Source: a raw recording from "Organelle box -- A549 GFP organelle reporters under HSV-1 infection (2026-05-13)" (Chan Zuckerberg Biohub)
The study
Live A549 human lung adenocarcinoma cells, each well carrying one GFP-tagged organelle marker, were filmed either uninfected or infected with mCherry-tagged herpes simplex virus 1 (HSV-1) at MOI 3. The collection pairs organelle, label-free, nuclear and virus channels over time. With this marker there are 9 uninfected fields (well D5) and 16 infected fields (well C5).

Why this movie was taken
It is one uninfected control field, for comparison with infected wells; no virus was added here. Top left: GFP-RAB11A, a marker for recycling endosomes (maximum projection, which may not span the cells' whole depth). Top right: label-free phase reconstructed from brightfield, one plane. Bottom left: the virus's mCherry channel, one plane. Bottom right: Hoechst (DNA), one plane. Spinning-disk confocal, 0.352 µm per pixel. Eight frames, 3 h apart, 0 to 21 h after virus was added to the infected wells; cells can move, divide or detach unseen between frames. Fluorescence has fixed contrast and gamma 0.7, and the brightest parts can saturate. Bleaching, drift and focus are uncorrected. Fields of one well may overlap and are not independent replicates. The field was not chosen for any event.

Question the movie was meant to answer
Without infection, do the RAB11A signal, cell appearance, nuclei and mCherry channel change over 21 h, and if so how?

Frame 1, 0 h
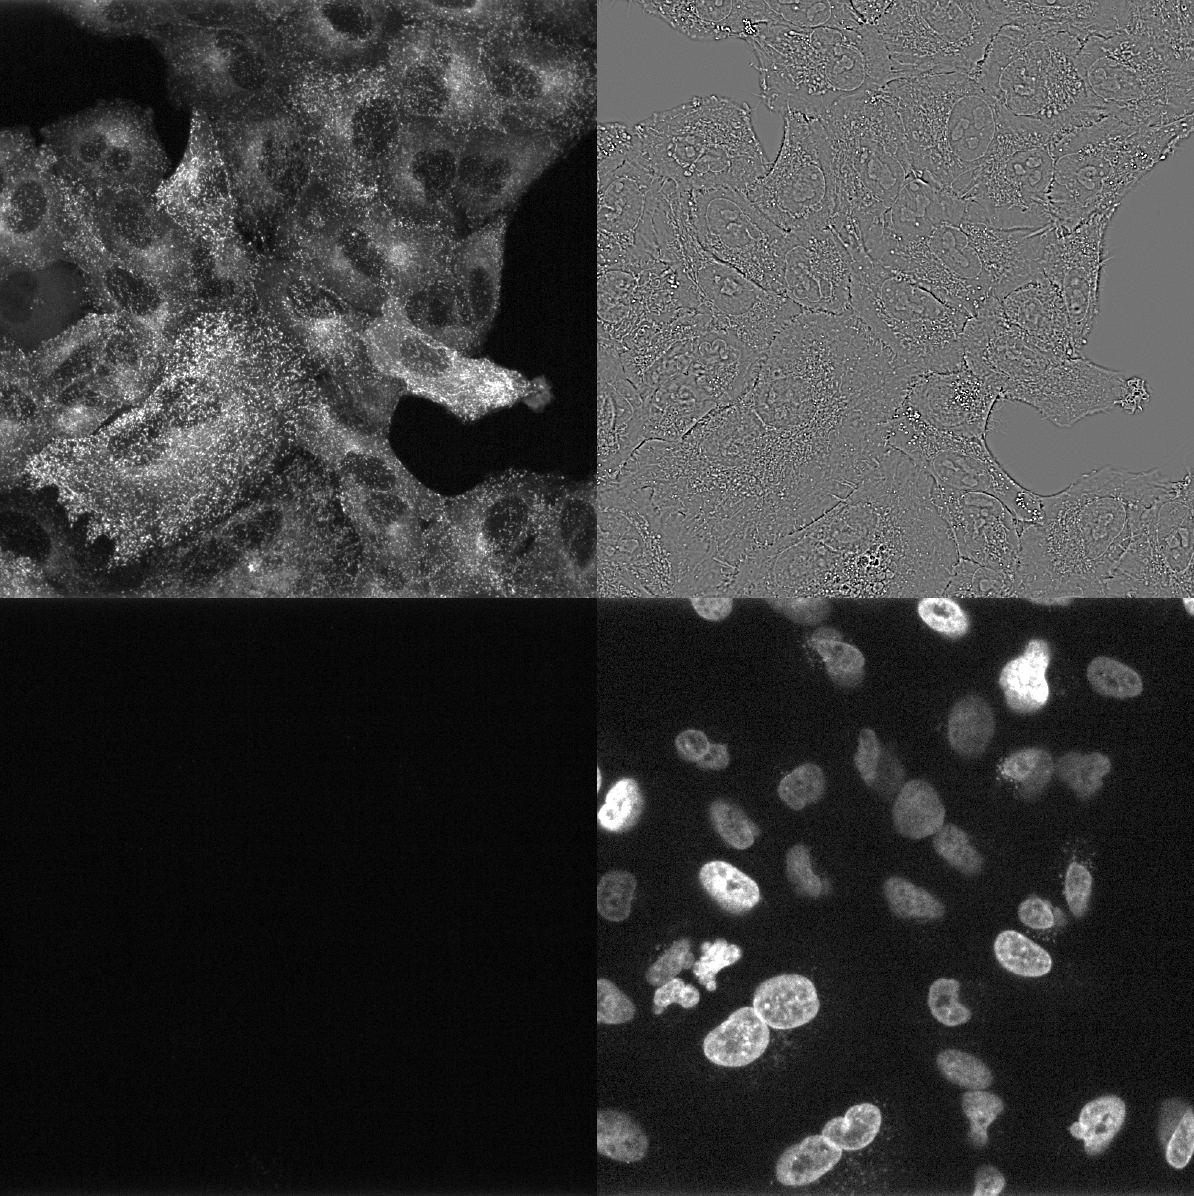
RAB11A is a small GTPase that cycles between cytosol and membrane. On recycling endosomes, it recruits motor adaptors and tethers that return internalised receptors and adhesion proteins to the cell surface. In many cell types these carriers run along microtubules between a pericentrosomal hub and the cell edge. This uninfected field asks how that system and its host cells drift over 21 h without HSV-1, so that such drift is not mistaken for a viral effect.

At 0 h the A549 cells form a spread, adherent sheet with open gaps, and phase shows intact nuclei, nucleoli and granular cytoplasm. GFP-RAB11A marks scattered puncta, excluded from nuclei, and many cells also carry a hazier juxtanuclear concentration, probably the recycling hub plus cytosolic protein. Cells differ widely in brightness, most likely through unequal expression. The largest, a spread cell with a toothed margin, is packed with puncta and appears binucleate, with two big abutting nuclei, suggesting failed cytokinesis and probably polyploidy. Another bright cell extends into a gap and ends in a blebbed tip.

Nuclei vary in size and Hoechst brightness and several are lobed, heterogeneity that is therefore present without virus; no clear mitotic figure is visible. Hoechst-positive specks beside some nuclei could be dye in lysosomes or mitochondrial DNA. The mCherry channel is dark, as expected without virus.

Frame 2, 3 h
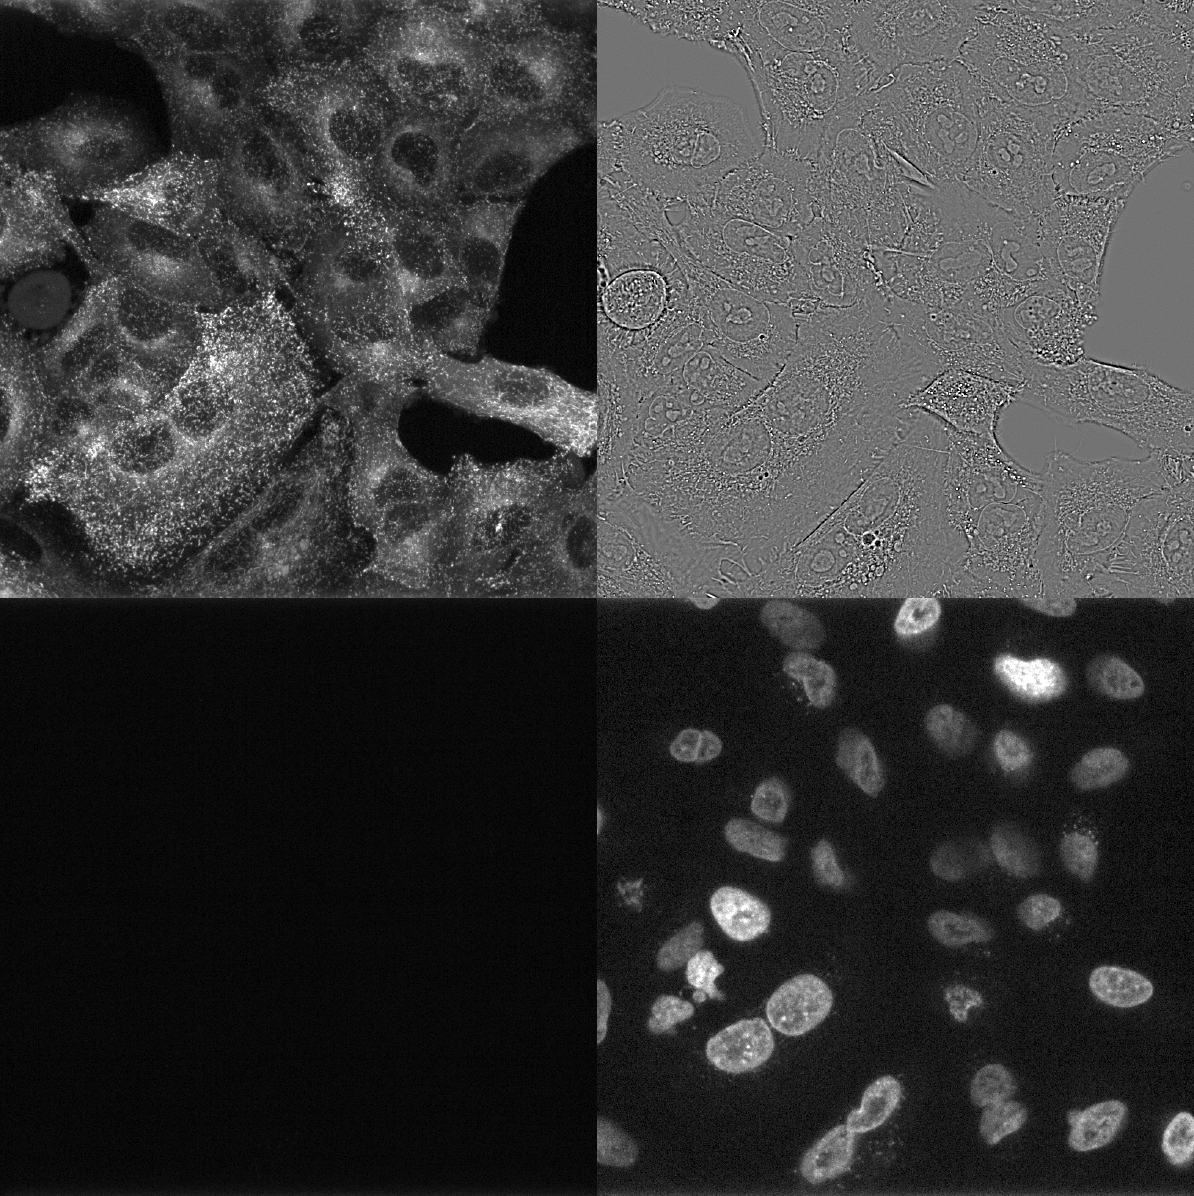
The uninfected sheet is both cycling and migrating. At one edge of the field a low-expressing cell has rounded up, its nuclear outline replaced by a small ragged chromatin mass, most likely prometaphase. Its GFP-RAB11A is nearly uniform; the label was already sparse there at 0 h, so mitotic release from membranes is only a possibility. So rounding and irregular Hoechst in this control need not mean viral damage. A second cell, beside the small gap, also shows shrunken, ragged chromatin, but stays angular and granular, so mitosis and early death remain open.

The bright cell at the gap has moved its nucleus roughly 35 µm outward. Its body now reaches the field edge and splits the open space into a small and a larger gap, and the blebbed tip is no longer seen, which suggests protrusion followed by nuclear translocation. The giant cell keeps two distinct nuclei, supporting binucleation, while its toothed margin has smoothed, probably through retraction. RAB11A puncta persist across the sheet, and mCherry remains dark.

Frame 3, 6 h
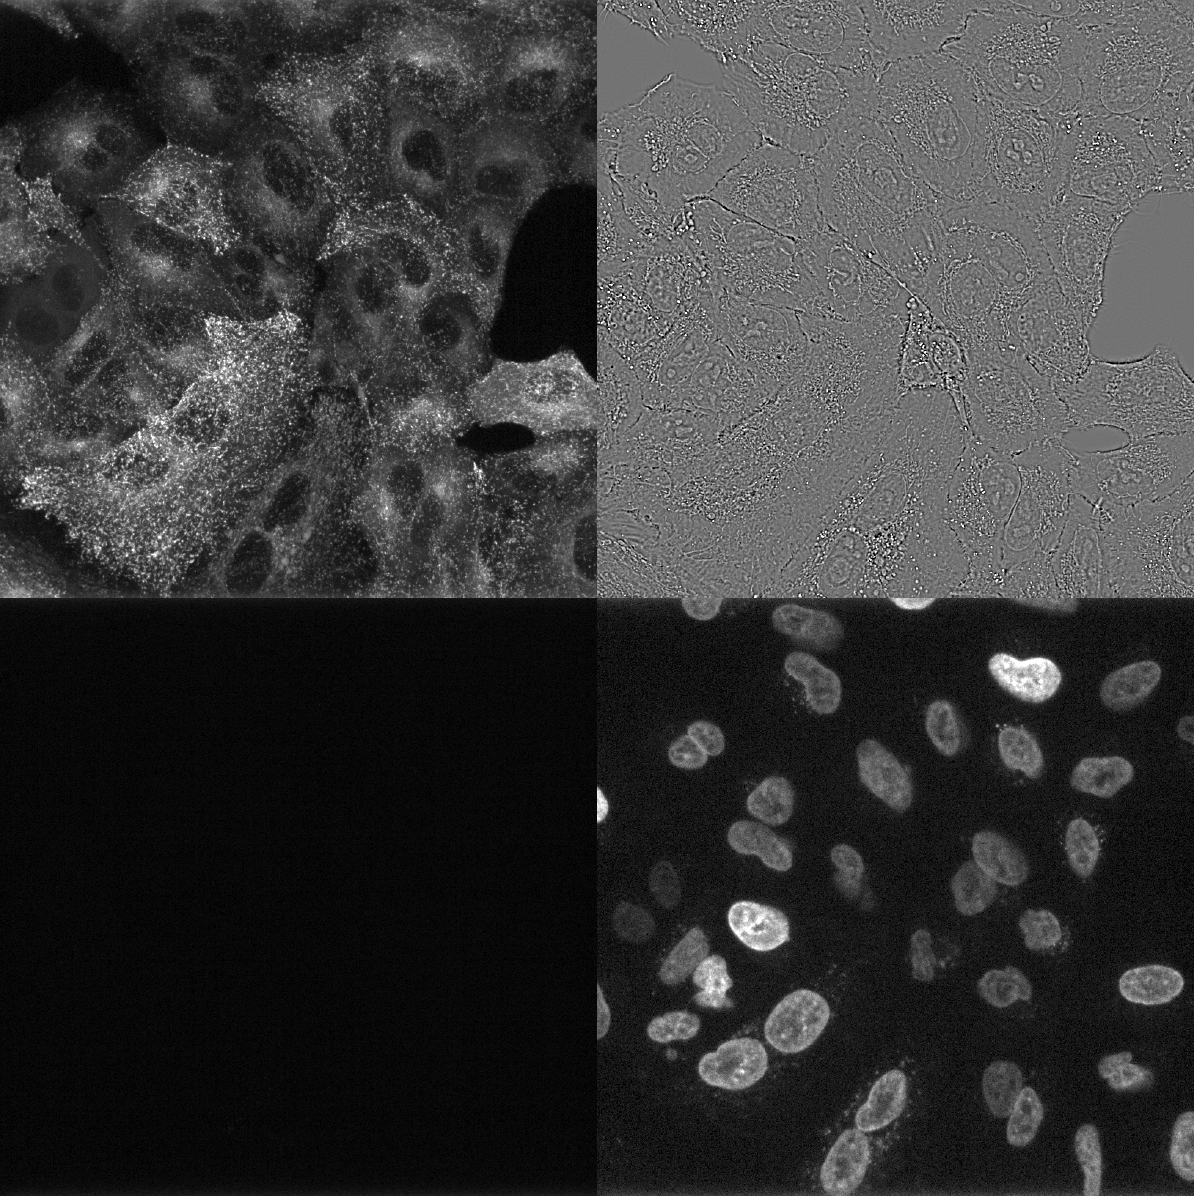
The uninfected sheet is completing a division and closing its gaps. Where the rounded low-expresser stood, two similar, dim nuclei now lie in flat cytoplasm, so chromosome segregation and respreading fit within 3 h, confirming the mitotic reading. No clear boundary separates the nuclei, so cytokinesis is unproven, and the GFP-RAB11A there is too faint to show endosomes reassembling.

The angular granular cell near the small gap has shifted inward by about 20 µm and is drawn into long thin processes. Its chromatin is smooth again: one small, dim nucleus is in focus, holding much less Hoechst signal than the nucleus at 0 h, beside a fainter body ringed by Hoechst specks. A daughter lying next to a sister in another plane would look like this, so division after 3 h is possible; a shrunken, stressed nucleus is the alternative. The cell remains attached.

Neighbours have spread into the open spaces: the small gap is roughly half as wide, and the larger ones have shrunk. Protrusion and migration probably drive this, since one division adds little area. RAB11A stays punctate, with similar cell-to-cell differences, and mCherry remains dark. Some nuclei look crisper, probably from focus.

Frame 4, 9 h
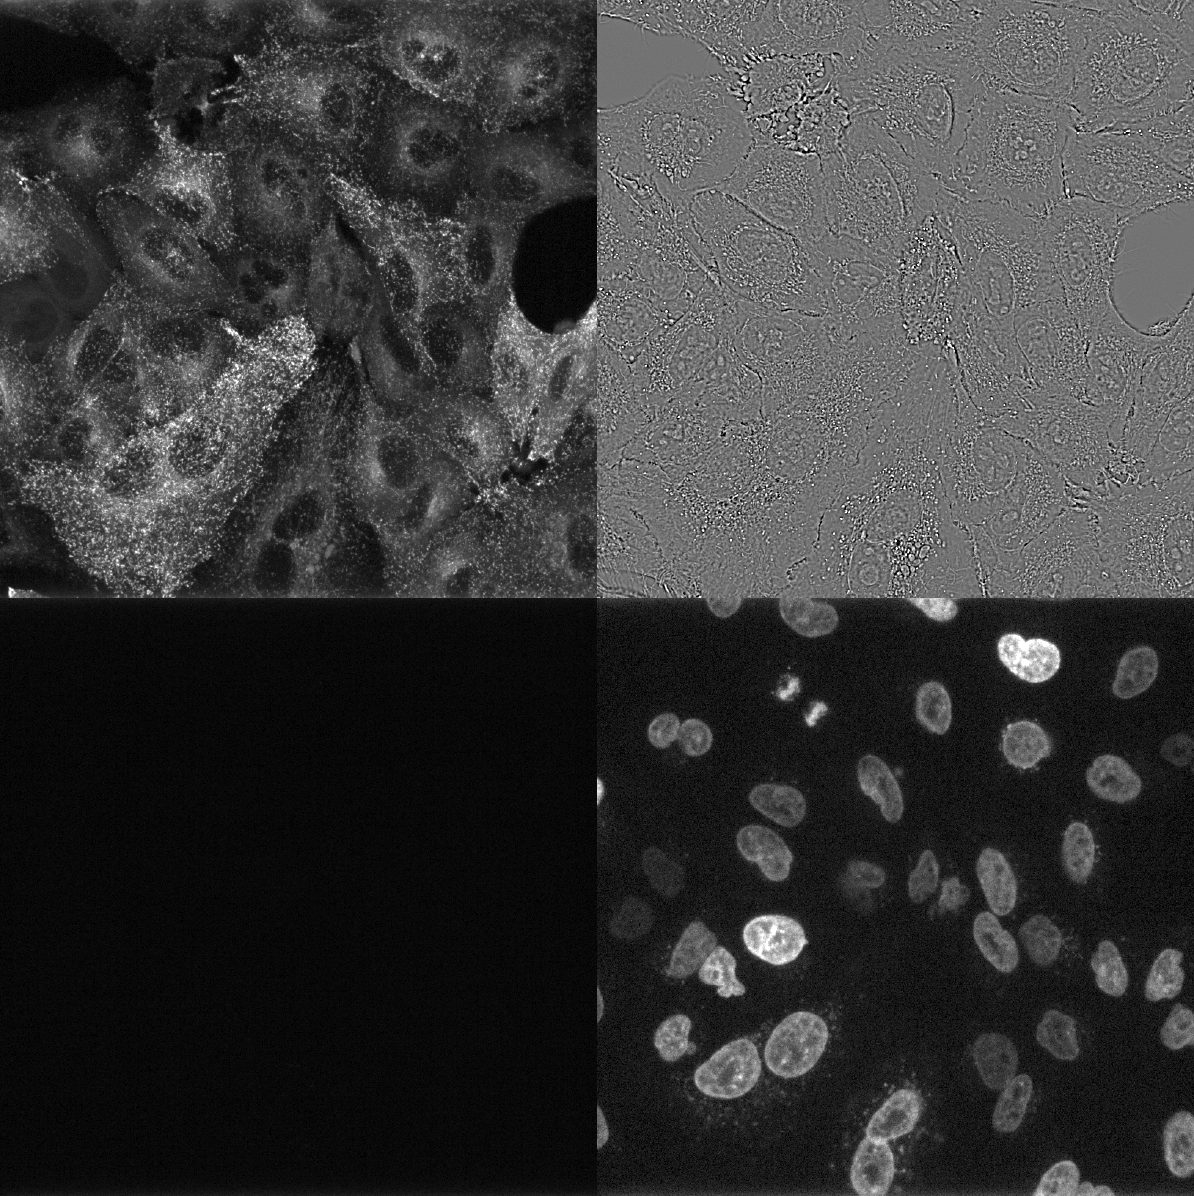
The uninfected sheet is still dividing. Beside the upper gap, a cell that was flat and interphase at 6 h is now in late anaphase or telophase: two compact chromatin masses of nearly equal Hoechst content lie about 12 µm apart in a constricted, rough-surfaced body. Its GFP-RAB11A is mostly dim and diffuse, with bright clusters at one margin. In other cells RAB11 endosomes enter the cleavage furrow and midbody (PMC3310825), but these clusters could belong to a neighbour.

The bright cell at the larger gap has probably divided unseen: its single large nucleus is replaced by two smaller ones in similarly bright, punctate cytoplasm, suggesting that both daughters inherited the label. Neighbours have nearly sealed the small gap, and the larger one keeps shrinking.

The granular cell has moved about 25 µm and respread as a spindle. Two small nuclei, one smooth and one still ragged, now lie about 12 µm apart in its granular cytoplasm, so the ragged chromatin at 3 h was probably a mitosis, if an untidy one. The giant cell remains binucleate, and mCherry stays dark.

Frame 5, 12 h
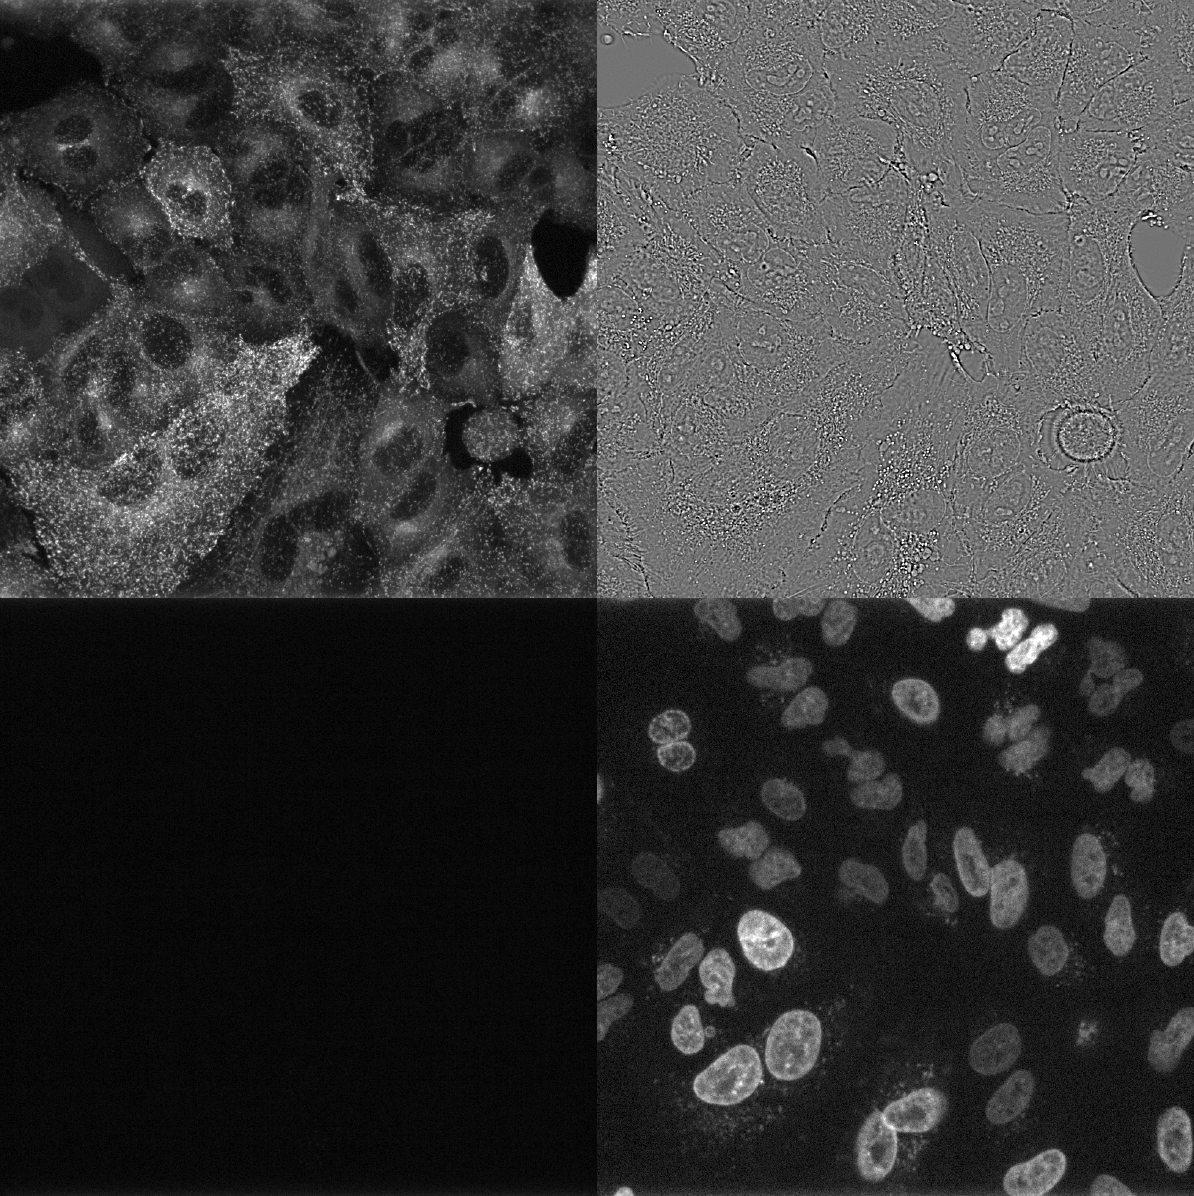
A wave of divisions has passed through the upper half of the uninfected sheet. The telophase pair has become two flat interphase nuclei, and at least five other nuclei at 9 h have been replaced by pairs or clusters. Most were probably unseen mitoses, although lobulation without division could mimic some. The brightest nucleus is among them: it has become two lobed masses with a cell border between them in phase and a RAB11A hub on each side, so these are two daughter cells. One carries a satellite body, so missegregation is likely in some divisions. Repeated Hoechst illumination is a possible stressor, untested here.

A cell beside the corner gap that has held two touching nuclei since 0 h is probably in prophase: its chromatin is coarse and rimmed, its nucleoli are no longer visible in phase, and its RAB11A hub has drawn into a bar between the nuclei. Occludin brings recycling endosomes to the centrosome for spindle assembly in mammary cells (PMC11321699); early G1 is a weaker alternative.

Another cell has rounded up where the small gap had sealed, with ragged chromatin, probably prometaphase. Its retraction reopens about 140 µm² of bare space, and it keeps mottled, punctate GFP-RAB11A, which argues against complete release from membranes in mitosis.

The granular cell's two nuclei are now about 18 µm apart, as separating daughters would be. The giant cell stays binucleate and puncta-rich, and mCherry stays dark, so the nuclear fragmentation seen here is not viral.

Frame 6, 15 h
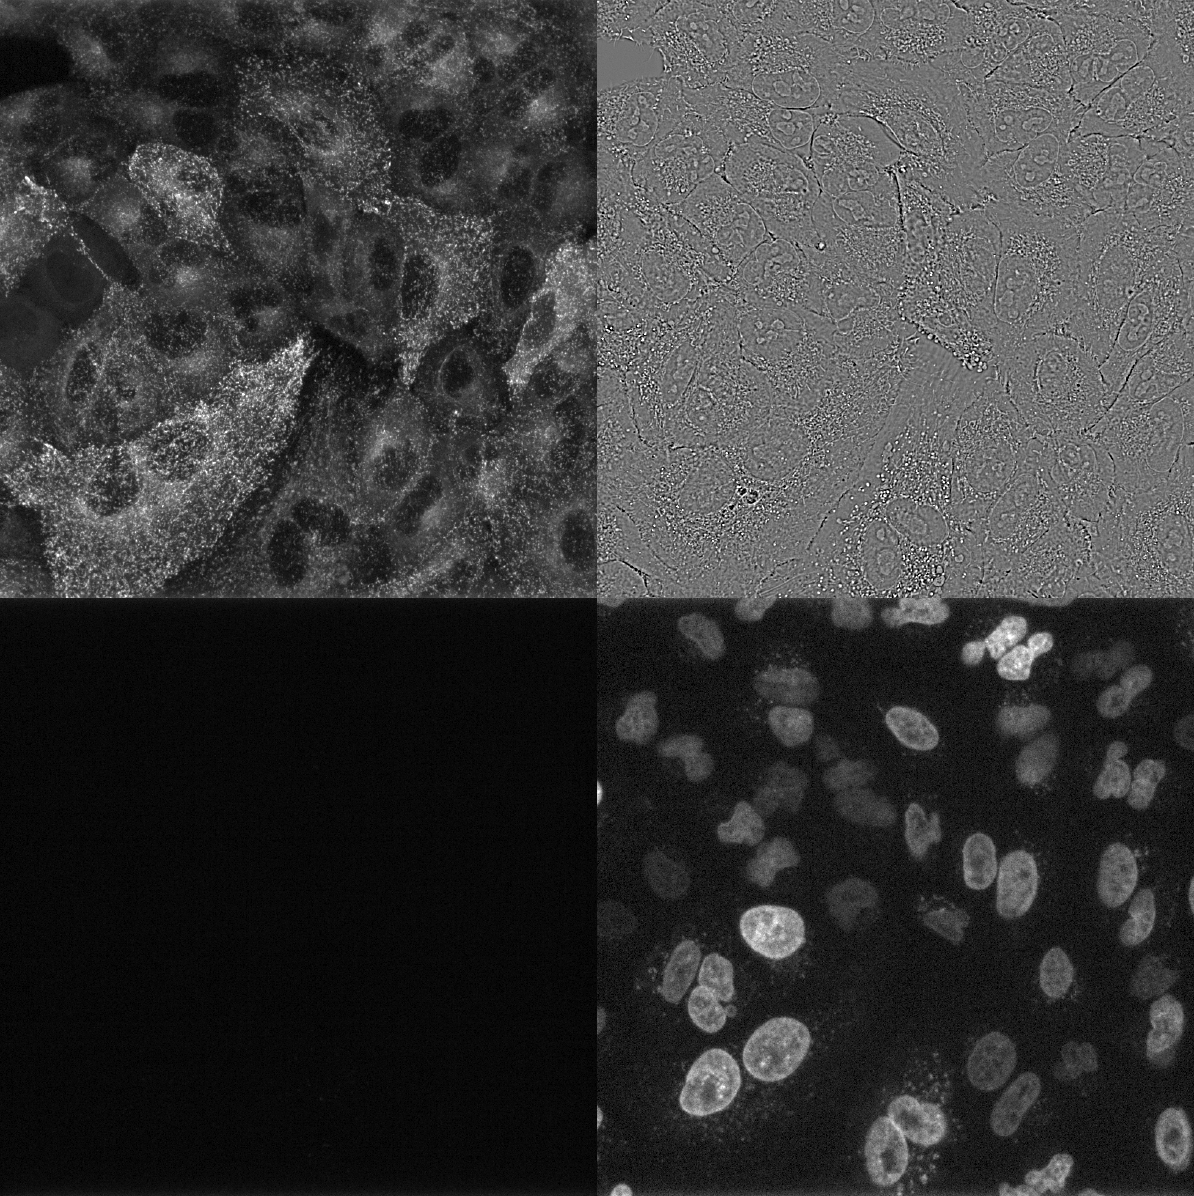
The uninfected sheet has become nearly confluent as dividing cells return to interphase. Neighbours have sealed the right-hand gap, leaving only the corner space open. The cell that had rounded up over the former small gap has flattened and closed the bare patch around it. One dim, lobed nucleus lies in its place; a second nucleus of similar dimness and size, not seen at 12 h, lies about 40 µm away. The two are probably sisters that moved apart, though slippage with a single nucleus is not excluded.

The binucleate cell beside the corner gap has probably divided, which fits prophase at 12 h. Its two touching nuclei, about 10 µm apart with a RAB11A-rich bar between them, have given way to two irregular nuclei about 22 µm apart, each with visible nucleoli and its own juxtanuclear RAB11A hub. So two nuclei in one cell do not by themselves bar a cell from mitosis.

One nuclear triplet now appears as two smoother bodies, so some lobulation was temporary or hidden by focus. The two daughters of the brightest nucleus keep a border between them and stay lobed, making simple early-G1 reshaping less likely there.

In the lower binucleate cell, granules and Hoechst-positive specks are more conspicuous, possibly from dye-loaded lysosomes or focus. RAB11A stays punctate in the giant cell, and mCherry stays dark.

